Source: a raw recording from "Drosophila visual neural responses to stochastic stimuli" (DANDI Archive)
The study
The authors alter ion channel expression in single neuron types of the fruit fly motion-detection circuit and ask how input timing affects the speed tuning of the direction-selective T4 (light edges) and T5 (dark edges) cells. T4 receives excitation from Mi1 and Tm3 and inhibition from Mi4 and CT1.

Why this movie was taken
It is one of many recordings collected to compare T4/T5 responses between manipulated and control flies. This living female has RNAi against the calcium channel cacophony in Mi4. T4 and T5 in the optic lobe carry GCaMP6f (brighter when calcium rises), imaged by two-photon microscopy at 930 nm. Left: fluorescence. Right: change from each pixel's 25th percentile in the clip (dF/F), black -100%, white +642.8%. The clip covers 0 to 59.69 s in 195 frames, each averaging 4 raw frames at a stated 13 Hz (a series header says 3 Hz, taken as an error), so brief events are blurred. It is only the first 780 of 12762 raw frames. Visual stimuli were used in the session, but their content and timing here are not stored. Horizontal stripes or uniform flicker are probably stray stimulus light. Prior motion correction can leave black margins and jumps; 62 raw frames were moved back. Scale and orientation are unknown; bleaching is uncorrected.

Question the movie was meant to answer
Does T4/T5 calcium signal change during the recording in this fly, and if so where and when?

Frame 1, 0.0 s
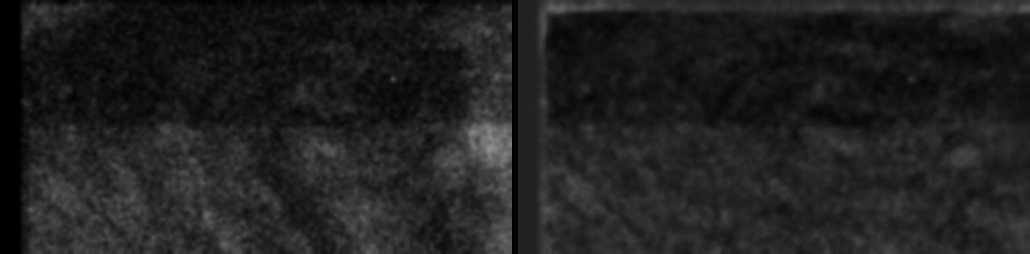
T4 and T5 are the first strongly direction-selective neurons in the fly's ON and OFF pathways. In other work, T4 dendrites compare signals from neighbouring points in the medulla: Mi1 and Tm3 excite at the centre of the dendrite, while GABA from Mi4, CT1 and C3 inhibits at the null side [PMC7069908, PMC6338461]. T5 does a similar job in the lobula with different inputs, and both send axons to the lobula plate. Cacophony carries the calcium that triggers transmitter release at fly synapses studied so far [PMC11828482], so its knockdown should weaken Mi4 inhibition, which might alter how strongly T4 responds and which speeds it prefers. T5, which is not among Mi4's reported targets, should be less affected.

At this moment the T4/T5 processes are mostly near resting calcium: GCaMP6f shows dim, patchy, obliquely streaked neuropil, probably bundled axons and terminals, and dF/F there stays close to baseline. One compact spot stands slightly above its surroundings, perhaps a terminal with modestly raised calcium, though a single frame cannot separate this from noise or movement. The tissue above a straight horizontal edge keeps only about half the signal of the tissue below it, whatever its anatomy, as expected if two of the four averaged scans have no data there; it does not mark silenced neurons. No clear visual response is established yet.

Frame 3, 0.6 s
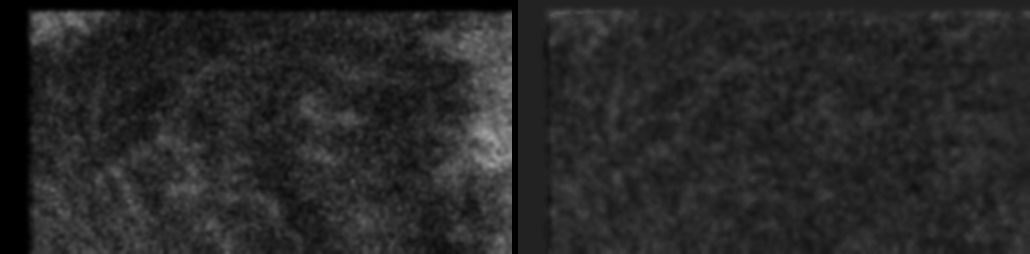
T4 and T5 stay near resting calcium over this interval. By 0.6 s dF/F is almost uniform and close to baseline across the neuropil, with no group of terminals rising above its neighbours. The brighter patches along one flank and in a corner of the GCaMP6f image barely stand out in dF/F, so they probably mark denser expression or more tightly packed processes rather than activity.

The dark band deepened to about a quarter of the signal beside it, moved its straight edge, then vanished, affecting all tissue within it regardless of anatomy. That step fits three of the four averaged scans being displaced and left blank, and rules against inhibition of T4/T5.

The compact spot faded within about 0.3 s. GCaMP6f could decay that fast, but the registration shift could also explain it. So far nothing here shows an effect of weaker Mi4 inhibition.

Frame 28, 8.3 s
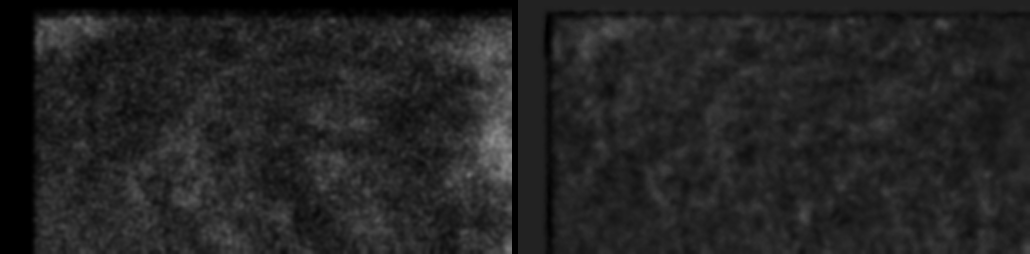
T4 and T5 stay close to resting calcium through these eight seconds. No group of processes brightens together and no wave of calcium crosses the neuropil, as might be expected if a moving edge were driving neighbouring columns in turn. The dense flank and corner keep their brightness in GCaMP6f, supporting the view that they reflect expression or packing. The corner's faint dF/F outline comes and goes with sideways shifts of the tissue, so it is probably displacement.

One small spot in the deeper neuropil rises weakly above its neighbours at 4.3 s, perhaps again at 7.1 s, and at 8.3 s. Its return to one place could mean a single terminal with intermittent calcium entry, but two of those moments share a similar tissue shift, so I hold this loosely.

Low activity fits T4/T5 waiting for an effective stimulus. It does not test the Mi4 knockdown: dF/F hides any raised resting calcium, and there is no control here.

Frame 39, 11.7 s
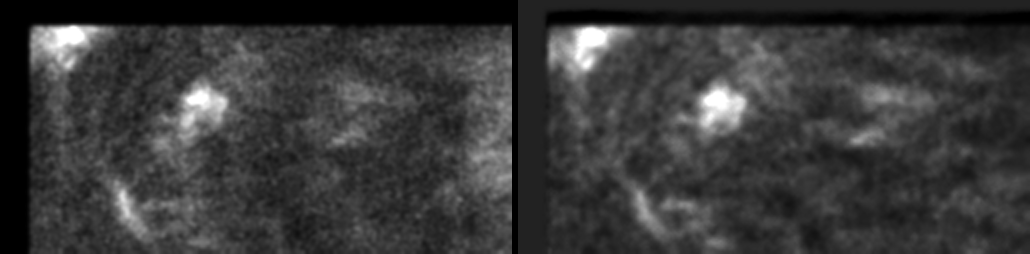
Separate groups of T4/T5 processes now undergo a strong calcium rise, the first convincing response. It begins weakly near the deep edge: from about 8.9 to 10.5 s a spot and neighbouring patches there brighten in both the main neuropil and the area toward the dense flank. The curved strand, faint at 8.6 s, brightens through 10.5 to 11.1 s with the corner neuropil, and by 11.7 s a compact cluster and some streaked processes toward the dense flank have joined, while the tissue between stays much dimmer.

Meanwhile a uniform brightening climbs from about 8.5 s, adding nearly the same signal to dim and bright tissue. That is probably stray light from a brightening screen, so the cells are likely seeing an ON stimulus, which should favour T4. The patchy rises stand well above it, so they are local calcium entry in dendrites or terminals.

A moving edge could recruit retinotopic columns in turn, or subtypes preferring different directions could respond one after another. The tissue also shifts, so focus could contribute to the strand. The corner, which I read as dense expression, now seems to hold responsive processes too. Any role for weakened Mi4 inhibition remains untested.

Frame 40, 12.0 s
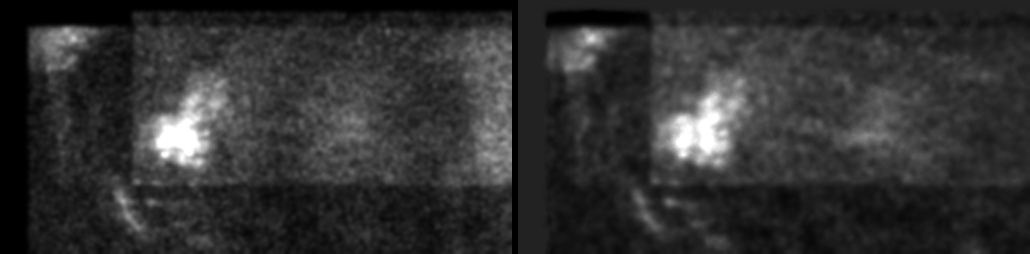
T4/T5 calcium now peaks in processes next to those that led 0.3 s ago. The compact cluster's upper part weakens while its lower, strand-facing side brightens strongly in GCaMP6f and dF/F. The curved strand stays in nearly the same place, so a shift of the whole tissue doesn't easily explain the change. Neighbouring terminals or dendrites are probably being recruited in sequence, as a moving edge would do across retinotopic columns, with calcium already being cleared from the first group. Two positions can't establish a travelling response, and spontaneous activity remains possible.

The corner neuropil and strand dim, but both lie in straight-edged regions where probably some averaged scans were displaced, leaving blank margins, so I can't read this as calcium decay or Mi4 inhibition. A displaced scan could also add misplaced signal to the cluster and blur the deeper streaks. Nothing here isolates an effect of the Mi4 knockdown.

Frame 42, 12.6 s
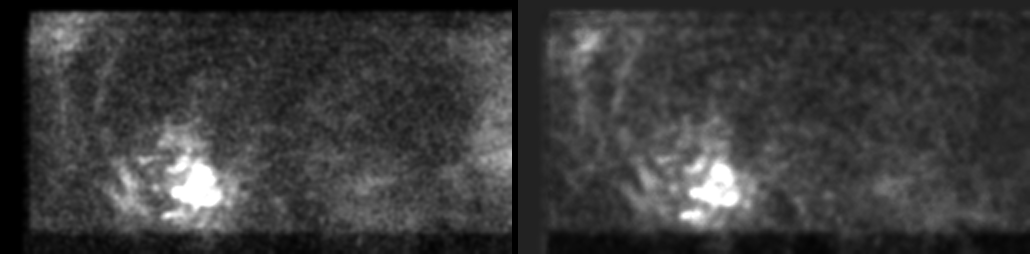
T4/T5 activity keeps advancing through the neuropil, which strengthens the case for a travelling calcium response. The cluster that peaked at 12.0 s falls to a faint residue, while its deeper neighbours become the brightest processes by 12.6 s, their short branches now distinguishable. The curved strand, corner and dense flank do not move with this front, so neither tissue drift nor a simple focus change explains it well.

A weaker group of processes toward the dense flank shifts in the same direction at a similar pace. Two separate T4/T5 arbor fields may therefore be following one stimulus, as expected if a moving edge or bar crosses their aligned retinotopic maps. Each column would brighten as its receptive field is crossed, then clear calcium within a few tenths of a second, plausible for GCaMP6f. A spontaneous wave is less likely but not excluded.

The strand beside the corner is visible again, supporting displaced scans as the cause of its earlier loss. Any effect of Mi4 knockdown on this response's size or speed tuning remains unresolved.

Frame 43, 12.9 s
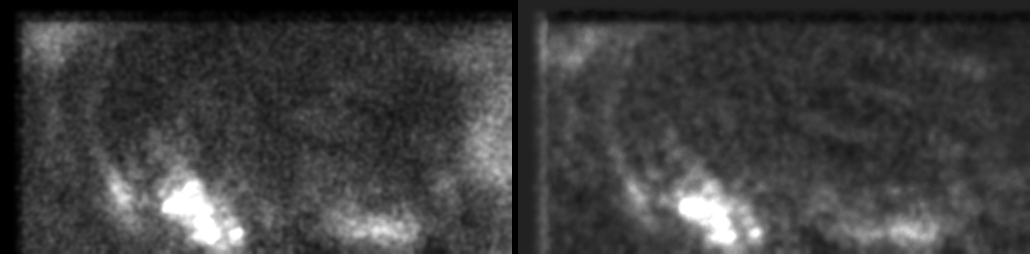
T4/T5 calcium now rises in processes still deeper in both arbor fields, so the response is still advancing. The brightest cluster of 12.6 s gives way to a differently shaped oblique group that reaches the edge of the imaged area, while the processes behind it dim. The second field, until now weak, brightens in GCaMP6f and dF/F into a broad band at a similar depth. This supports one moving feature exciting corresponding columns in two T4/T5 maps, though without the stimulus record that remains an inference.

The margins shift, showing that the tissue or its registration moved again, and the newly exposed strip was blank before. Corner and dense flank shift far less than the active groups, so displacement probably accounts for only part of the advance. The flank's dF/F climbs from about 40% to 60%, far below the several-hundred-percent rises in the active groups; displacement, scattered light from them or a weak response of its own could each explain that.

The lower end of the curved strand also lights up, perhaps as its own processes are recruited. Whether weaker Mi4 inhibition shapes the speed or strength remains untested.

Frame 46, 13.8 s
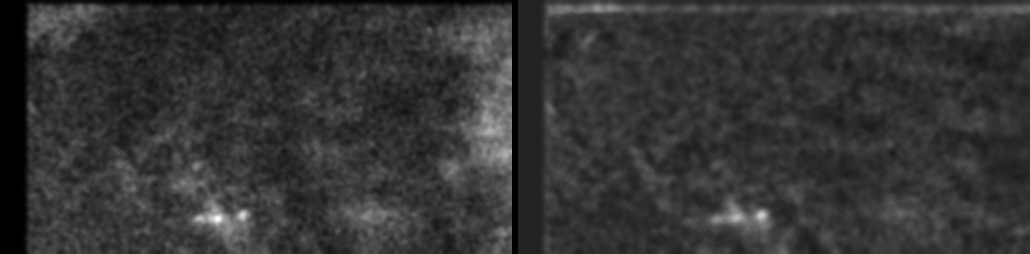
T4/T5 processes are now returning toward resting calcium, and the advance has stopped within the imaged area. The large oblique group breaks up by 13.2 s: its rear portion, recruited earlier, shrinks to small spots and is faint by 13.5 s, while its deepest part outlasts it as a short bar and a neighbouring spot, both weaker by 13.8 s but still clearly raised. This rear-to-deep order of decay fits sequential recruitment, with the last columns activated being the last to clear calcium. No deeper group takes over, so the drive either ended or passed beyond the edge.

The second field narrows to a bright core at 13.2 s, then loses about three quarters of that signal by 13.8 s, and the curved strand fades too. This shared decline supports a common drive, probably visual. The dense flank stays visible, arguing against general focus loss.

The lingering spots probably reflect GCaMP6f decay from a strong peak, perhaps with residual calcium entry. Without a control, neither the duration nor the decay can be credited to weaker Mi4 inhibition.

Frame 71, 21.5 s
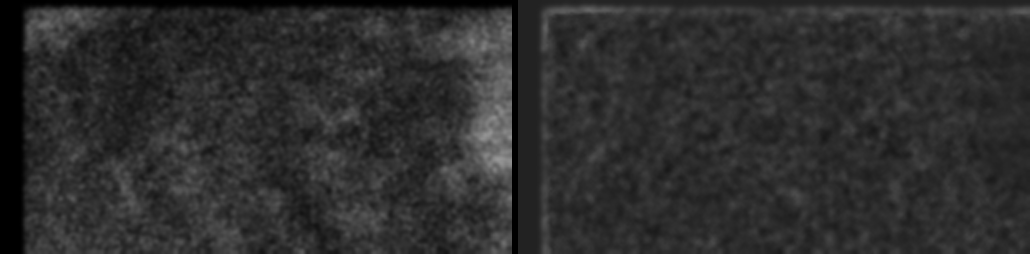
T4/T5 calcium has finished clearing, and the neuropil returns to rest. The last bright spots of the deep oblique group, still strong at 13.8 s, are almost gone by 14.2 s and lost by 14.5 s, and the second field has also faded. That is within GCaMP6f's usual decay, so prolonged calcium entry after the response isn't needed to explain them.

No second travelling response is evident through 21.5 s. dF/F stays nearly flat across the field but about 30 to 45% above its level before 8 s; the extra signal is nearly the same in dim and bright tissue, so it is probably stray light from a screen that stayed bright rather than raised T4/T5 calcium. The tissue patches seen before the response remain visible in GCaMP6f, so the processes are in view but quiet. T4/T5 thus responded as the light came up and ignored the steady brightness that followed, as expected of motion detectors.

The corner rises slightly in dF/F around 17.8 s and the curved strand around 19.1 s, but both are weak and accompany tissue shifts, so they are probably displacement. Quiet during steady light doesn't show that Mi4 inhibition is intact.

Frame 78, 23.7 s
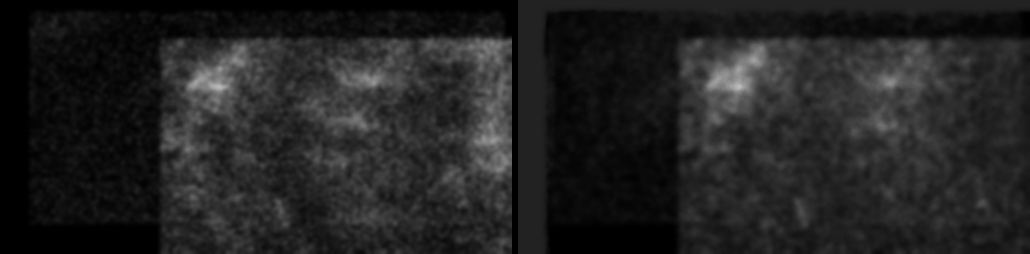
T4/T5 processes begin a second response after more than eight quiet seconds. Two separate groups rise at 23.4 s, and by 23.7 s the one nearer the corner has grown from two patches into a strong oblique cluster in GCaMP6f and dF/F, while the one toward the dense flank rises less.

The uniform background that had stayed high since the first response has been falling since about 21.5 s. If it is stray light, the screen is darkening, so these groups probably answer an OFF stimulus, which should favour T5, whereas the first response came with rising light.

A thin, straight strand appears at 22.8 s and reaches farther by 23.1 s. It runs across the front of the corner to the image margin, a different course from the curved strand, and it appears just as the tissue shifts, so a process brought into the imaged plane explains it as well as calcium does. The flank stays roughly in place, arguing against the cluster being merely the displaced corner.

The neuropil beyond the straight edges goes dark, probably because most averaged scans lack data there, not through inhibition. Any travelling front, or Mi4 effect, is not yet evident.

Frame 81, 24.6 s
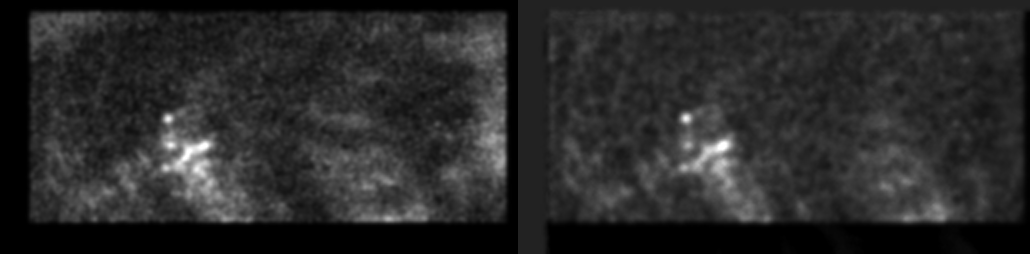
T4/T5 calcium now sweeps through the neuropil again in the same direction as about 12 s earlier, which strongly favours visual drive over a chance spontaneous wave. It is probably not the identical stimulus: the uniform background is falling here, where it rose during the first response, so an edge of opposite contrast moving the same way may be driving T5 rather than T4. The oblique group near the corner extends deeper by 24.0 s. By 24.3 s its upper part fades while compact, branched processes become brightest, and by 24.6 s a broader group beyond them reaches the edge of the imaged area. The second field follows in step, its activity passing from paired patches to a deeper focus and then to the edge.

Large displacements confuse the start, but from 24.3 to 24.6 s the margins and dense flank hardly move, so this part of the advance is real calcium change. One round spot stays bright as the front passes, probably a terminal or varicosity with a strong calcium load clearing slowly.

The neuropil that went dark is back near baseline, supporting missing scans. Repetition makes the drive clearer, but not the contribution of Mi4.

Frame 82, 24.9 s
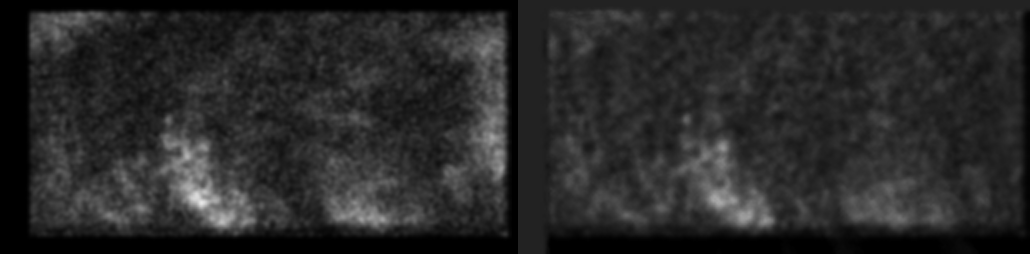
T4/T5 calcium has moved into the deeper processes of both arbor fields, reaching the same stage as at 12.9 s in the first event. The branched processes that dominated at 24.6 s fall to a faint mesh, while the oblique group beyond them becomes brightest near the edge of the imaged area. The second field condenses into a broad band at similar depth. Matching progress in both fields supports one moving feature crossing two retinotopic maps, in the same direction as before although the background light is still falling rather than rising.

The margin has shifted and exposes a little more tissue, but the round spot keeps its position as it dims, so sideways drift does not explain the advance. That spot loses most of its signal within about 0.3 s, so my earlier idea that it clears calcium slowly looks wrong. GCaMP6f could probably decay that fast once drive ends, though a small focus change might also explain the loss of its sharp neighbours. Mi4's contribution remains untested.

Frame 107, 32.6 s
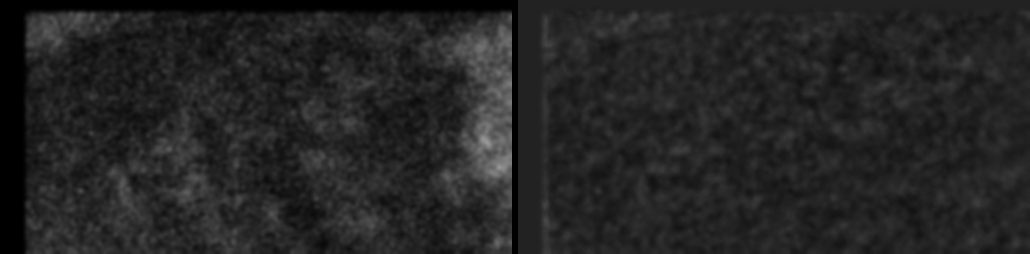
T4/T5 calcium clears from both arbor fields by about 25.8 s, ending the second response, and the neuropil then rests through 32.6 s. The oblique group that was brightest at 24.9 s is faint by 25.5 s and then falls to the mottling of resting GCaMP6f, as expected if drive ended and the cells pumped out or buffered their calcium. The loss takes less than a second, so GCaMP6f decay can account for it without prolonged calcium entry. Dense flank and corner stay visible, so the processes have probably gone quiet rather than left focus.

The uniform background keeps falling until about 28 s, back to its level before the first response, so the screen probably stays dark during this rest.

A straight oblique strand in the deep neuropil on the corner side is visible from 25.2 to 27.4 s. It is neither the curved strand nor the one seen at 23 s, and it comes with bright frame margins, so displacement probably brought it into view.

Two brief responses about 12 s apart, one with rising and one with falling light, fit bright and dark edges crossing the same receptive fields. Whether weaker Mi4 inhibition alters them still needs controls.

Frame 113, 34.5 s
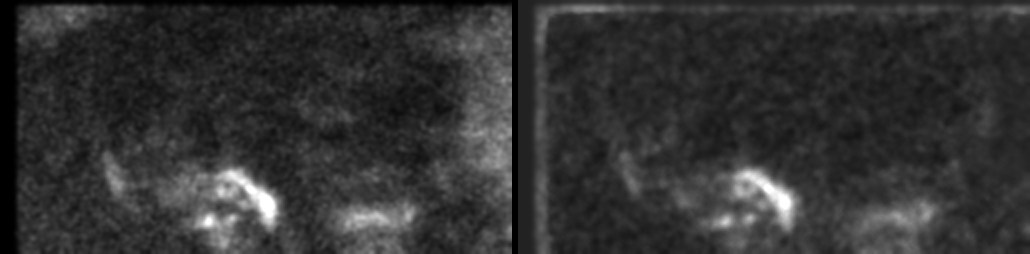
T4/T5 processes enter a third strong calcium response, 10 to 11 s after the second began and again as the uniform background light rises. It started to climb at about 32.5 s, so this is probably an ON stimulus like the first. Faint patches near the curved strand at 32.9 to 33.5 s may be a weak beginning, but scans lack the deepest strip, so I trust the rise only from 33.8 s, when a compact cluster brightens. By 34.2 s activity extends toward the dense flank and ends in an intense spot. By 34.5 s that spot stays in place and becomes the end of a bright arc, while the first cluster fades.

The second field rises in parallel, from a patch to a broad band at similar depth. The flank barely changes in dF/F, so displacement cannot explain this growth. The arc perhaps follows one process or several adjoining terminals. The first two fronts ended at the deep edge, but this response starts strongest there and so far spreads more sideways, so a different stimulus direction, T4/T5 subtype or focal plane is possible. Mi4's contribution remains untested.

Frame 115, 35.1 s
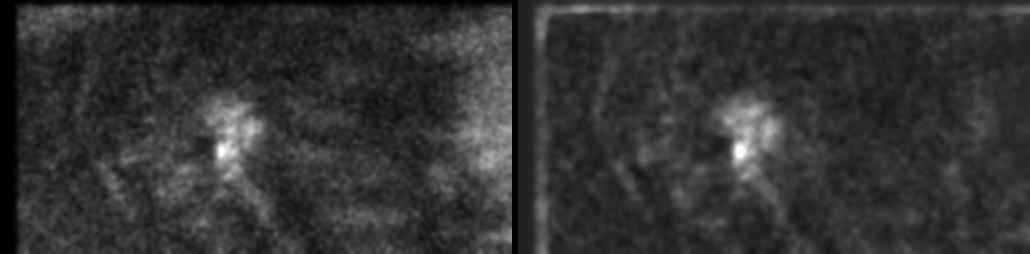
T4/T5 calcium now travels away from the deep edge, opposite to the first two responses. The arc gives way by 34.8 s to a bright spot at its shallow end and a ring-like cluster above it; by 35.1 s a broader group has lit up still farther from the edge, while the arc's deep limb persists only as a faint oblique strand. Margins and dense flank barely move, so this is calcium change rather than drift. I earlier called the spread sideways, but it now looks like the start of this reversed front.

The likeliest drive is a feature moving the opposite way across the retinotopic map, perhaps exciting T4/T5 subtypes with the opposite preferred direction. The second field's deep band falls to about a fifth of its peak by 35.1 s, leaving only a weak signal slightly farther from the deep edge, so it is not yet clear whether a front leaves there too. A small patch by the corner strand brightens briefly at 34.8 s. Mi4's contribution remains untested.

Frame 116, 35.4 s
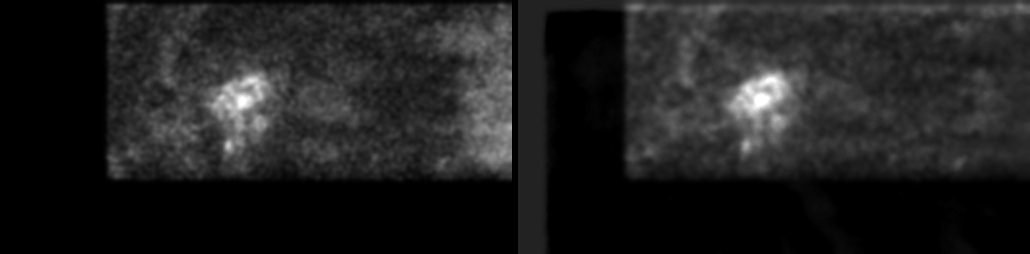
T4/T5 calcium advances another step away from the deep edge, so the reversed front continues. The diffuse group that was only starting to rise at 35.1 s is now the brightest in both GCaMP6f and dF/F, with a strong core and small looped branches, while the intense spot behind it dims sharply. That spot and its side neighbour stay nearly in place, so the new core is not simply the old spot displaced, despite the large jump in the margins.

This is the hand-over expected if a moving feature leaves one column's receptive field and enters the next: drive to the rear processes ends, and their calcium falls within about 0.3 s. The loops may be branches or boutons around unlabelled profiles of other neurons.

The deep limb and corner-side neuropil lack scan data, so their darkness says nothing about decay or inhibition. In the second field a weak patch lies level with the new core, much farther from the deep edge than the band of 34.8 s; it is only a little above resting fluctuation, so I hold a matching front there loosely. Mi4's contribution remains untested.

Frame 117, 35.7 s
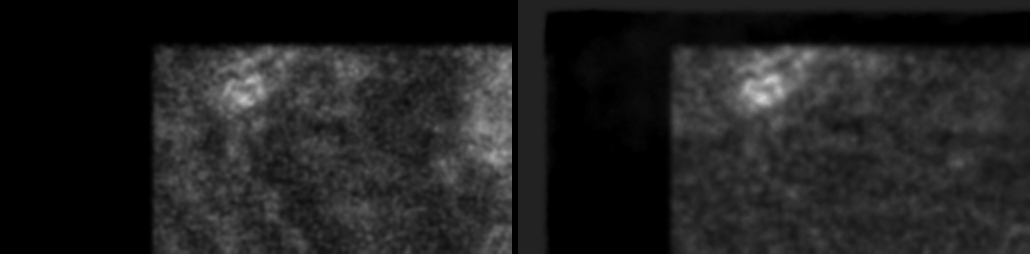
T4/T5 calcium is clearing from the processes that peaked at 35.4 s, while the reversed front probably takes one more step away from the deep edge. The strong core dims to a ring-like remnant in nearly the same place, and the spots behind it sink into resting mottle. Beyond it, oblique streaks that were near baseline are now raised in GCaMP6f and dF/F. Rear-first decay with recruitment ahead fits a feature leaving one set of receptive fields for the next. Missing scan data cut off the shallow end, so I can't tell how far the activity extends.

The deep neuropil has data again and is near rest, so the deep limb has cleared its calcium, or nearly so, within about 0.6 s of last being seen. In the second field, activity is also farther from the deep edge than at 35.4 s and about twice as strong, clearly above resting fluctuation. It is much weaker than the main group, but its position keeps pace, so both arbor fields are probably following the same reversed feature. Mi4's contribution remains untested.

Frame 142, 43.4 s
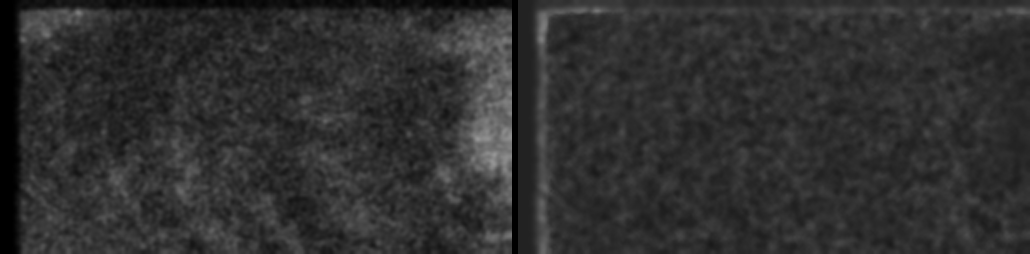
The reversed calcium response reaches the shallow edge and the corner neuropil as its last visible steps, and then T4/T5 return to rest. At 36.0 s the ring-like group has dimmed and oblique streaks extend from it to the shallow edge, and at 36.3 s a faint patch there marks the end of the front in the second field, which has kept pace with the main one. The corner is bright in GCaMP6f from 36.0 to about 37.2 s and faint again by 38.2 s. In the first response the corner was among the earliest areas to brighten in the front, so brightening last here fits a feature crossing the same retinotopic map in the opposite direction. Part of the corner's dF/F rise follows the image margin and could be displacement, and missing scans hid its onset at 35.7 s.

From 38.2 to 43.4 s nothing more than a weak deep patch near 38.5 s rises above its neighbours, although the uniform background stays as high as after the first response. The screen is therefore probably bright and steady again, and the cells are quiet under it, with calcium cleared once motion ended. Mi4's contribution remains untested.

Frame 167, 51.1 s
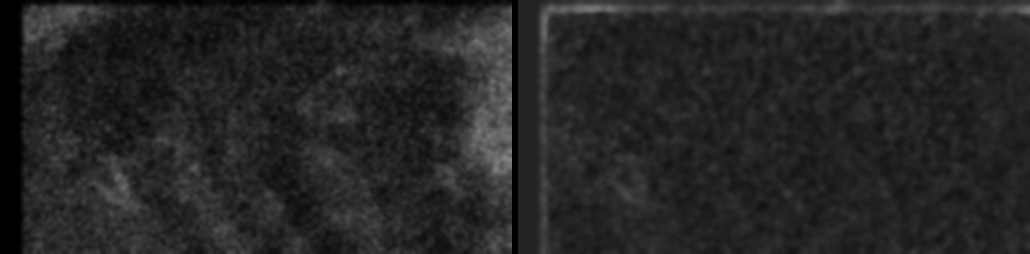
T4/T5 run a fourth response, a calcium front that again travels away from the deep edge. After rest, deep groups in both arbor fields brighten from 46.2 to 46.8 s, strongest in the second field. By 47.1 s activity appears at mid-depth, and at 47.4 s a compact group with two bright spots peaks there. At 47.7 s branches toward the shallow side light up, by 48.0 s a crooked chain of processes reaches across into the second field, and by 48.3 to 48.6 s only patches at the shallow edge remain. Each group brightens and fades within about half a second, so calcium is handed on from column to column in both maps, as a moving edge would do.

The front runs the same way as the third, about 12 s earlier, but now the uniform background begins to fall. If that is stray light, a dark edge is following the path of the earlier bright one, which should favour T5.

A thin straight strand near the corner shows from 47.7 to 48.3 s, on the course seen at 23 s. By 51.1 s most processes are at rest. A small looped group on the corner side is faintly raised, but resting fluorescence was already patchy there, so focus could explain it. Mi4's contribution remains untested.

